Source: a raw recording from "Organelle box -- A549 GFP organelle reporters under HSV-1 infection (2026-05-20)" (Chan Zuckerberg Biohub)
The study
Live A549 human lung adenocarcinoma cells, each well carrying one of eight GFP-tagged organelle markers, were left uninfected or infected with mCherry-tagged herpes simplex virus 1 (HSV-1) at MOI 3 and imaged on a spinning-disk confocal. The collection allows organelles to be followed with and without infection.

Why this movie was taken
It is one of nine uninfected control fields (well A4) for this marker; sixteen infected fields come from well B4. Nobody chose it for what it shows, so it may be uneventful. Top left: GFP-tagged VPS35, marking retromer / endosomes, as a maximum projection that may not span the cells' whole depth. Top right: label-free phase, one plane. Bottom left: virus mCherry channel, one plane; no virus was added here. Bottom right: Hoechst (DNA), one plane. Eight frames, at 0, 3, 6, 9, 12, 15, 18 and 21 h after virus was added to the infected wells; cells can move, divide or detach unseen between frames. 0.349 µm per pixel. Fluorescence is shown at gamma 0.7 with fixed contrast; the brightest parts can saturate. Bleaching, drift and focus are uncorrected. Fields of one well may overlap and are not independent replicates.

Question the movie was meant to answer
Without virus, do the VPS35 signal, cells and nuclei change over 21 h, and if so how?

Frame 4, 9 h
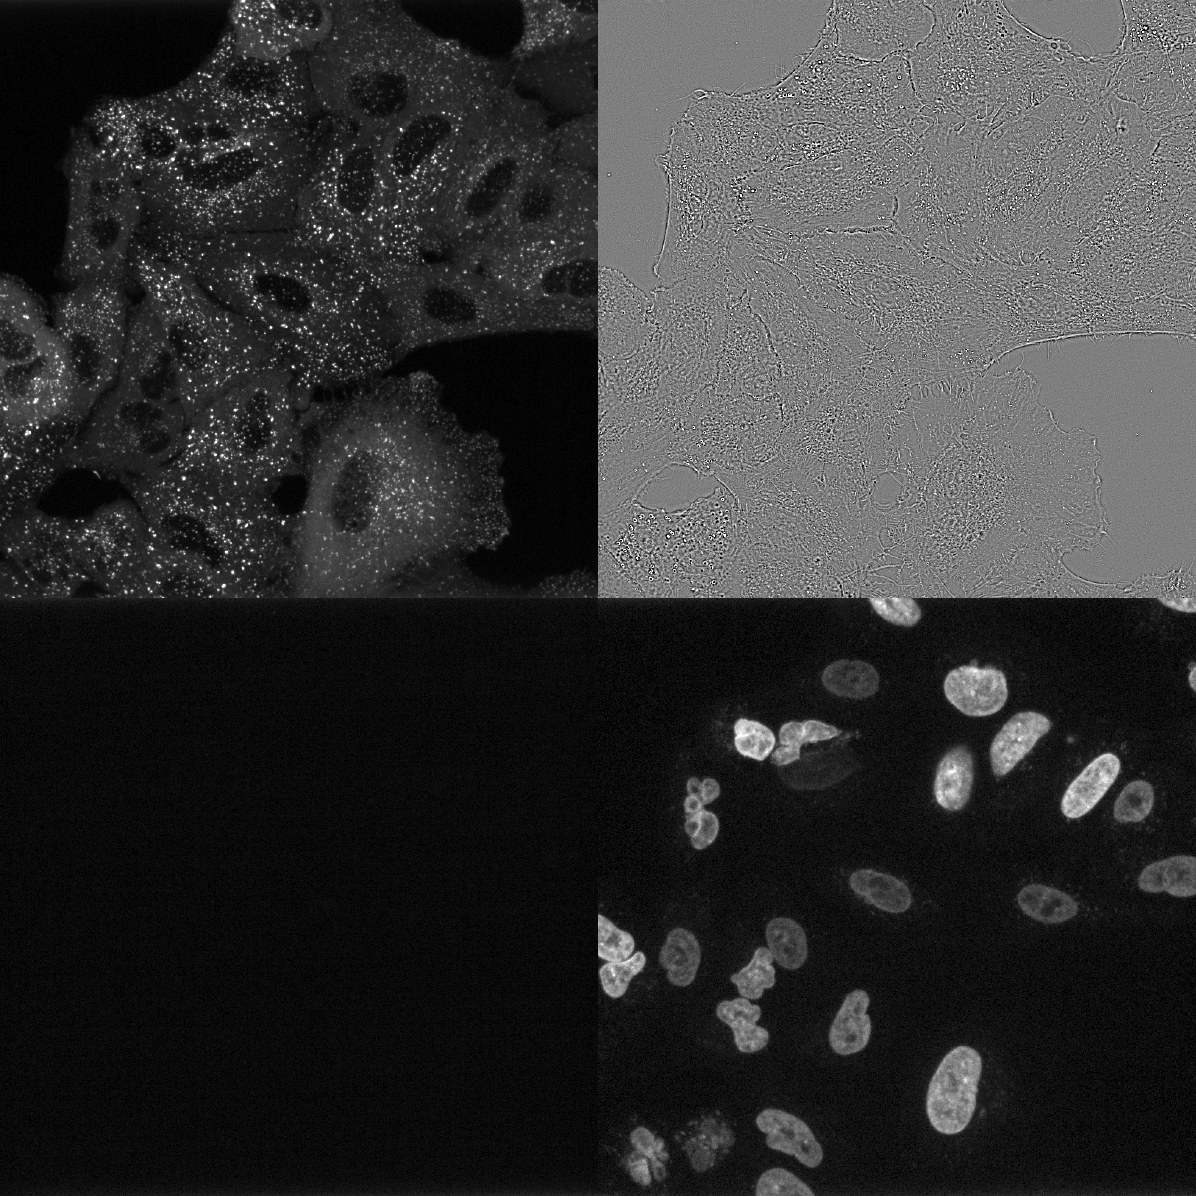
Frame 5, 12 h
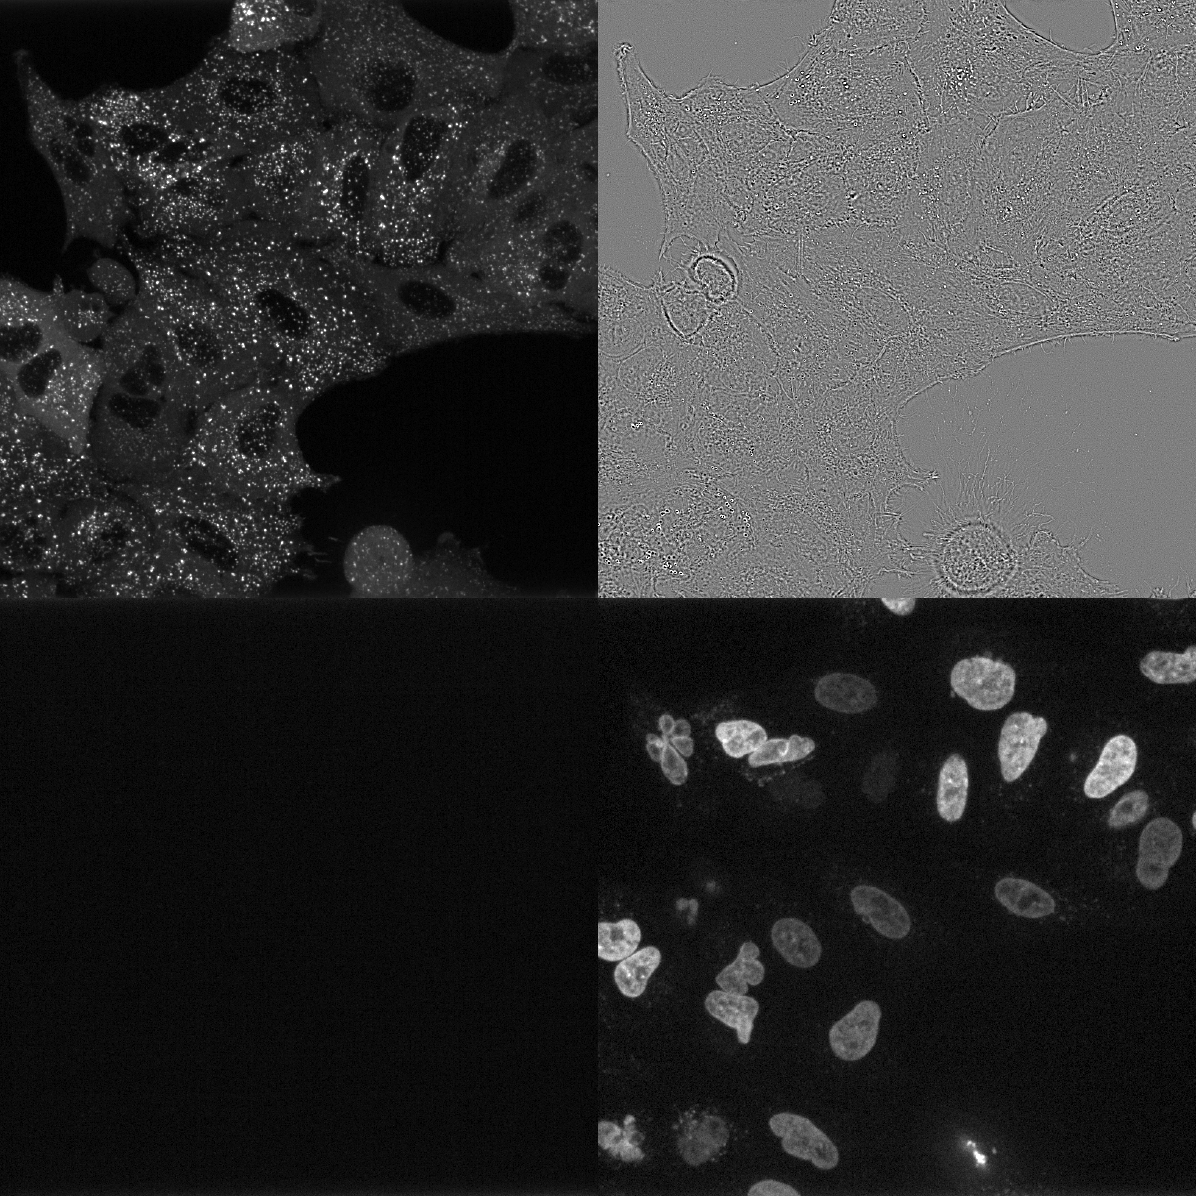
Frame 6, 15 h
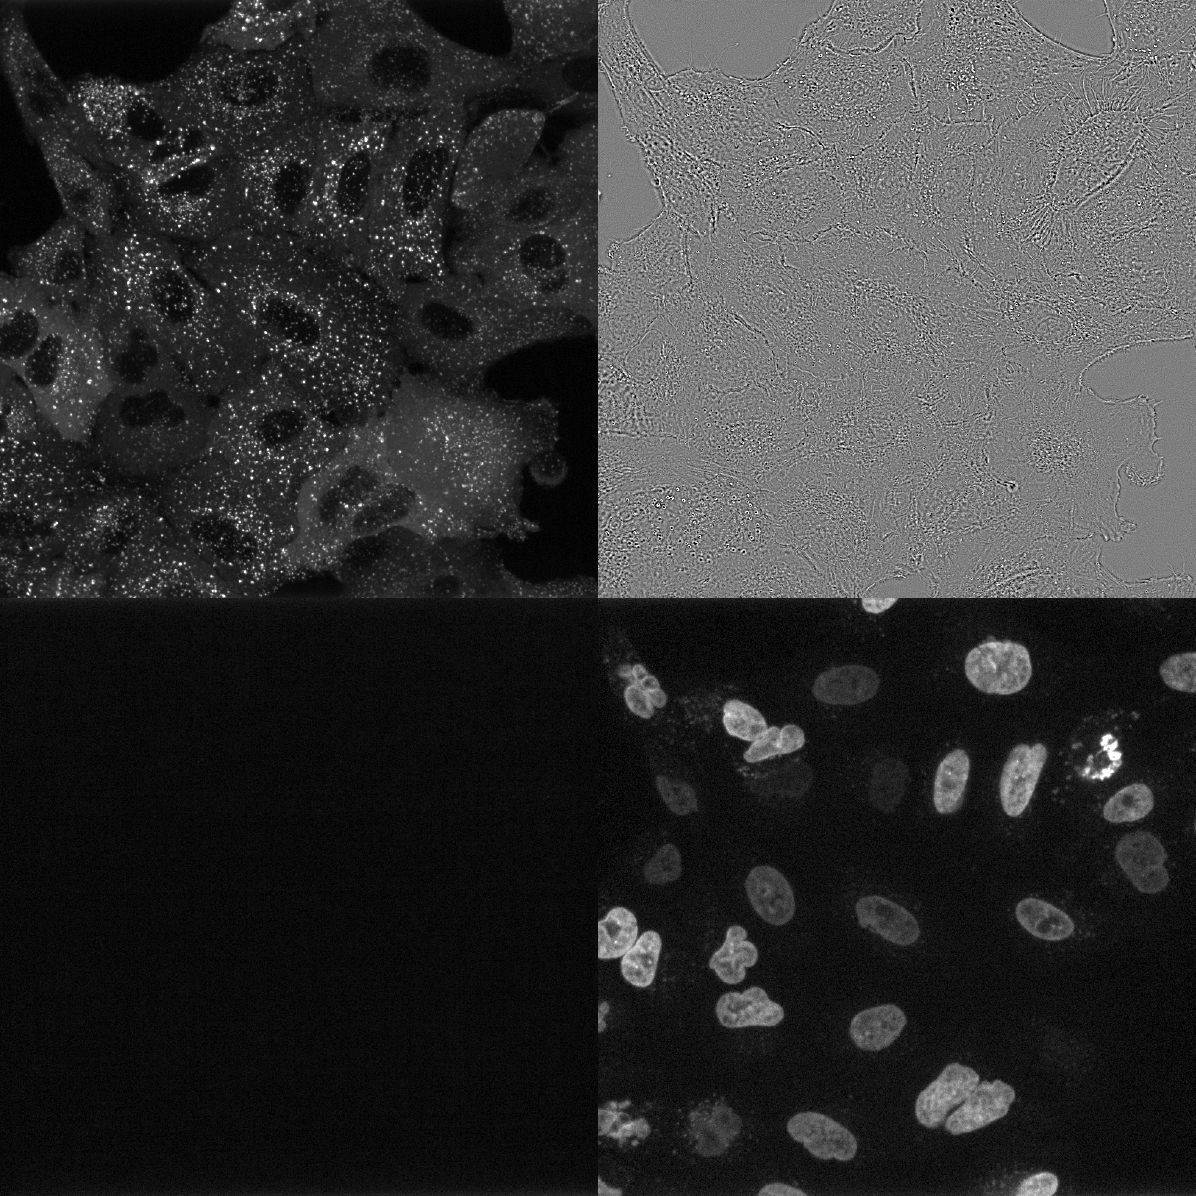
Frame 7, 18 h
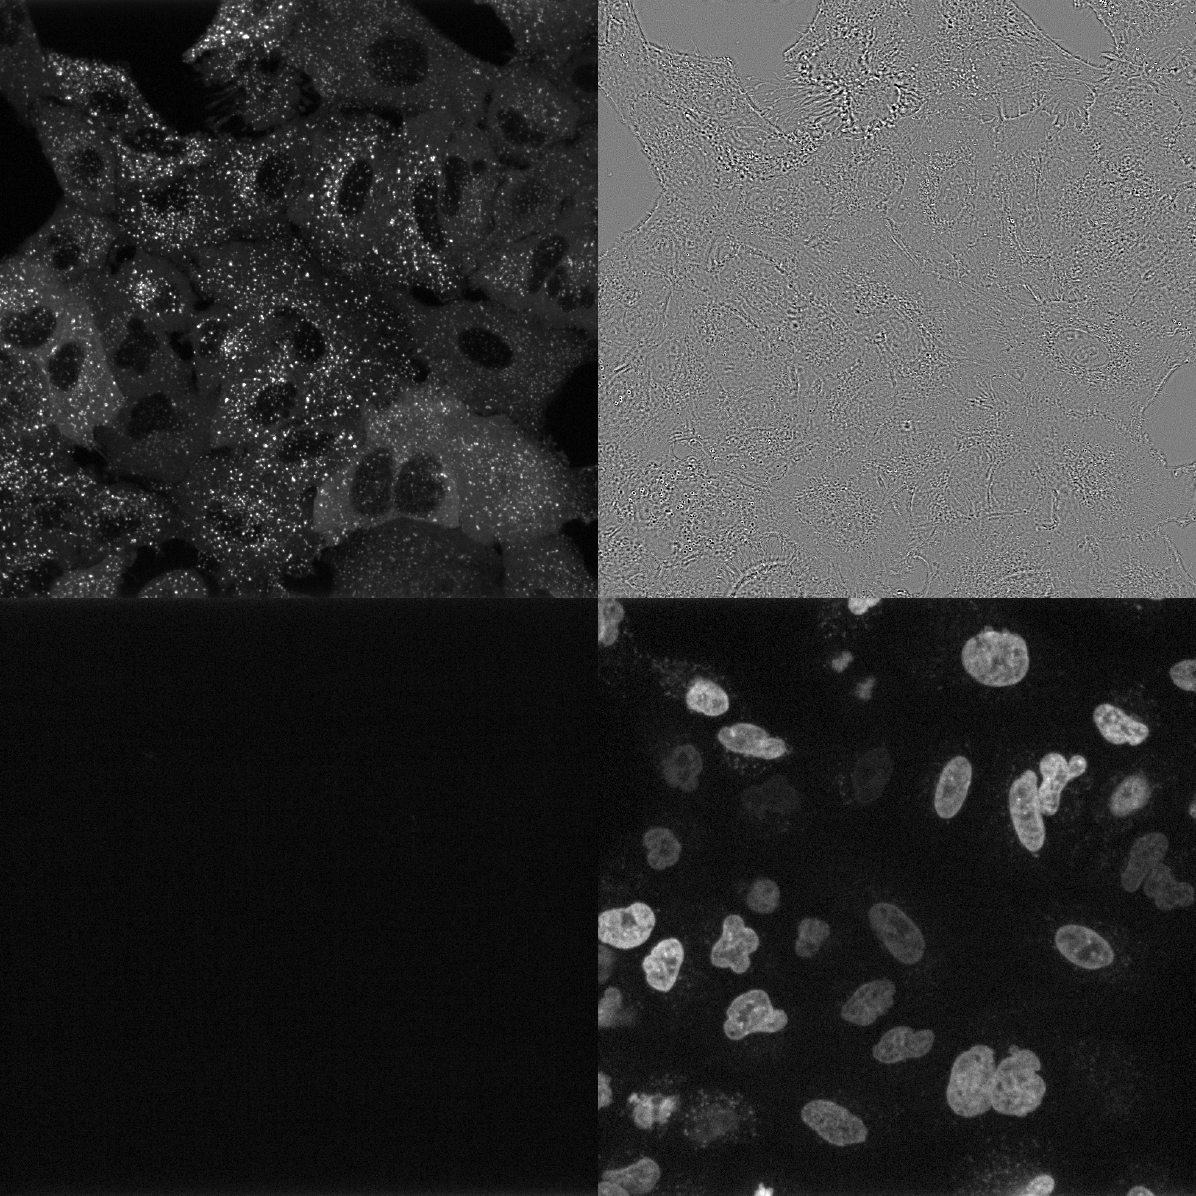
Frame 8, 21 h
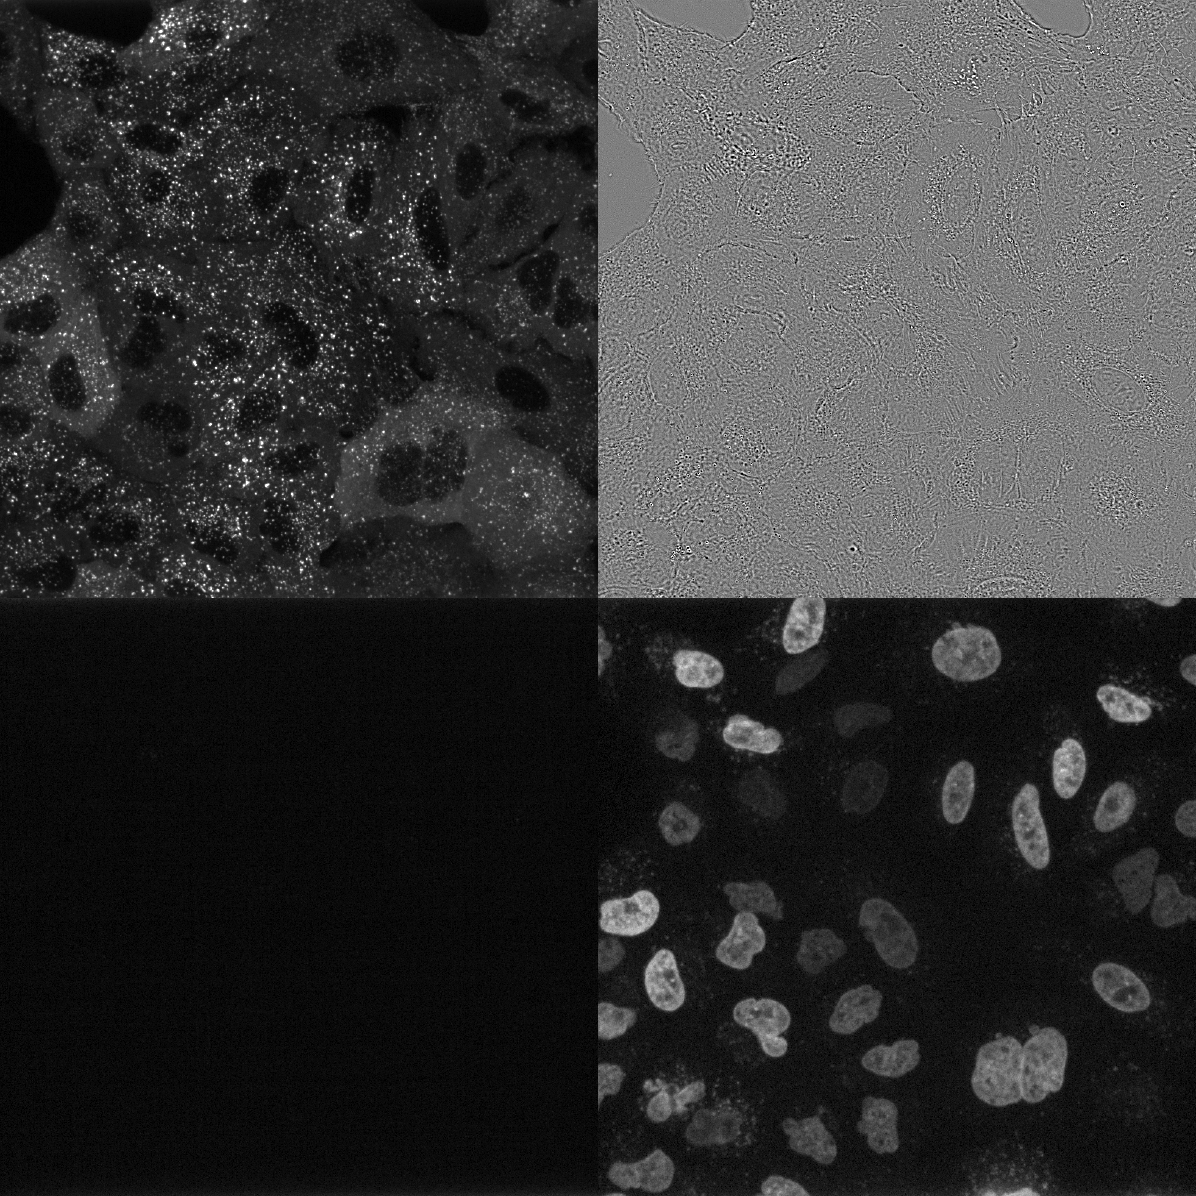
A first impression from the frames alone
A division that may have split cytoplasm but not chromosome sets, leaving a binucleate cell beside a moving anucleate cell body. The cell has one very large smooth nucleus up to 9 h. At 12 h a rounded cell with compact DNA lies near its position. At 15 h two abutting lobed nuclei sit on one side of a thin seam, and a larger spread part without a nuclear outline lies on the other. At 18 and 21 h the border is clearer and the nuclei stay pressed together. The part without a nucleus keeps its own VPS35 cluster, stays spread and helps close the gap. Inference: both chromosome sets stayed on one side of the furrow. If so, the anucleate body should have inherited a centrosome or another organizing centre able to gather endosomes, a natural test of how long retromer endosomes keep their arrangement without transcription. The parent nucleus was unusually large, so prior polyploidy may predispose to this. A hidden nucleus, overlapping cells or a fold are not excluded.

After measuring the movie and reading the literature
Possible nucleus-free sister after one giant cell divided
In one case, an unusually large uninfected lung cancer cell rounded up to divide and was replaced within three hours by two nuclei pressed together on one side and, across a faint seam, a spread part with no visible nucleus; whether that part is a separate cell is likely but not proved.

What could not be tested comes first. There is no membrane label, the furrow fell in the unseen 12-15 h gap, and I did not measure how often similar steps in VPS35 haze occur within one cell. That the two parts are separate cells is therefore an inference, from one event at three time points.

The parent was exceptional. Its single nucleus covered about 450-475 µm², twice the control median, with about three times the Hoechst signal. Polyploidy is likely, but one Hoechst plane cannot show it. At 12 h the spread cell was gone and a rounded cell with condensed DNA lay close by, ringed by retraction fibres.

From 15 h two large lobed nuclei lie pressed together, with a Hoechst signal (1483, 1481, 1367) like the parent's 1410. The spread part beside them shows no nucleus. In the GFP projection, nuclei appear as holes even when Hoechst is dim: core/ring median 0.30, 95th percentile 0.56, n=429. The lowest disc in the second part scored 0.90, 0.82 and 0.79. Against this, the ratio falls with time, 1-5% of true nuclei score as high, and the rim was not tested. Combined bright area and GFP match the parent at 15 and 21 h; the 18 h value is lower because its mask missed part of the cell.

The seam is the weak link. Haze falls across it at 3 of 3 times, but at 15 h much of the fall is a narrow ridge, and spot values from the two parts overlap. The best evidence for two cells is the 18 h corner, notch and phase edge, with the ring-like spot at 15 h. The notch is not evident at 21 h.

The maximum projection matters both ways. Overlap or a fold could create the ridge and step, and bright endosomes above a nucleus could fill its hole; the 429-nucleus control limits the second, not the first. Single-plane Hoechst could miss a nucleus. The gamma display was undone, and frames are not repeated.

I put a separate nucleus-free body at 0.65 and a seam within one binucleate cell at 0.25. Mechanism, centrosome inheritance and any role of polyploidy are untested.

No similar pair was evident in 0 of 4 other movies, by eye, and the automatic search was not specific. Nearest opened work shows tetraploid cells enclosing several chromosome masses in one daughter, and artificial cytoplasts are known to spread. What remains new is one spontaneous, apparent nucleus-free partner. The archive's full GFP and phase stacks could settle the seam.

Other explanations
1. One binucleate cell after plain cytokinesis failure, the seam being a fold, ruffle or thickness step: about 0.25. For: overlapping haze in the two parts, a ridge at the 15 h seam as a fold or overlap would give, notch seen clearly at 1 of 3 times, no membrane label. Against: seam at all 3 times, 18 h corner and separate outline, separate organelle cluster.
2. Hidden or small nucleus in the second part: about 0.04. For: 1-5% of nuclei escape the test, the ratio falls to 0.79, a faint Hoechst patch. Against: the parent's DNA signal is already in the pair.
3. A neighbour that moved in, or a rounded cell that is not the parent: about 0.06. For: 3 h gaps and the nearby frame edge. Against: empty gap at 12 h, dim neighbours, conserved area and DNA signal.
4. A border between the two nuclei too, giving three bodies: not excluded (phase line); it would still leave a nucleus-free body.

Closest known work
Nearest: PMC7250578 (opened at keyword passages). In newly tetraploid cells, multipolar anaphases often enclose DNA of two or more poles in one daughter, giving binucleate daughters. Same: incomplete cytokinesis and a binucleate daughter. Differs: partners carry DNA. Left as new: only the apparent nucleus-free partner, without drugs, in one A549 event.
PMC10413984 (opened): review of cytokinesis failing along one plane of a multipolar division.
PMC3325936 (opened): anillin loss gives oscillating furrows that regress; possible mechanism.
PMC5797227 (opened): drug-induced monopolar cytokinesis; no anucleate product in passages read.
PMC7500557 (opened): artificially enucleated cells spread; states polarity and 1D/2D migration persist. So spreading without a nucleus is expected.
PMC5355243: binucleation by bridge regression. PMC5438690, PMC3382600, PMC13325660: no keyword match. PMC6721694, PMC3208627: polyploid or multipolar divisions, no anucleate product in passages read.
PMC1913206 (not opened): fission yeast made without nuclei.
From memory, untested: furrows between chromosome-free centrosomes in PtK cells.

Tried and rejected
Hidden nucleus: made unlikely, not impossible, by the hole test. Faint Hoechst patch as an out-of-focus nucleus: unlikely, because it is granular and without an outline. Point haze samples: position-sensitive and overlapping between the parts. GFP sums at low thresholds leaked into neighbours; redone with displayed masks, of which the 18 h one failed. Automatic search for other nucleus-free territories: not specific. DNA conservation alone is not distinctive: another division kept its signal too (1127 to 1114).

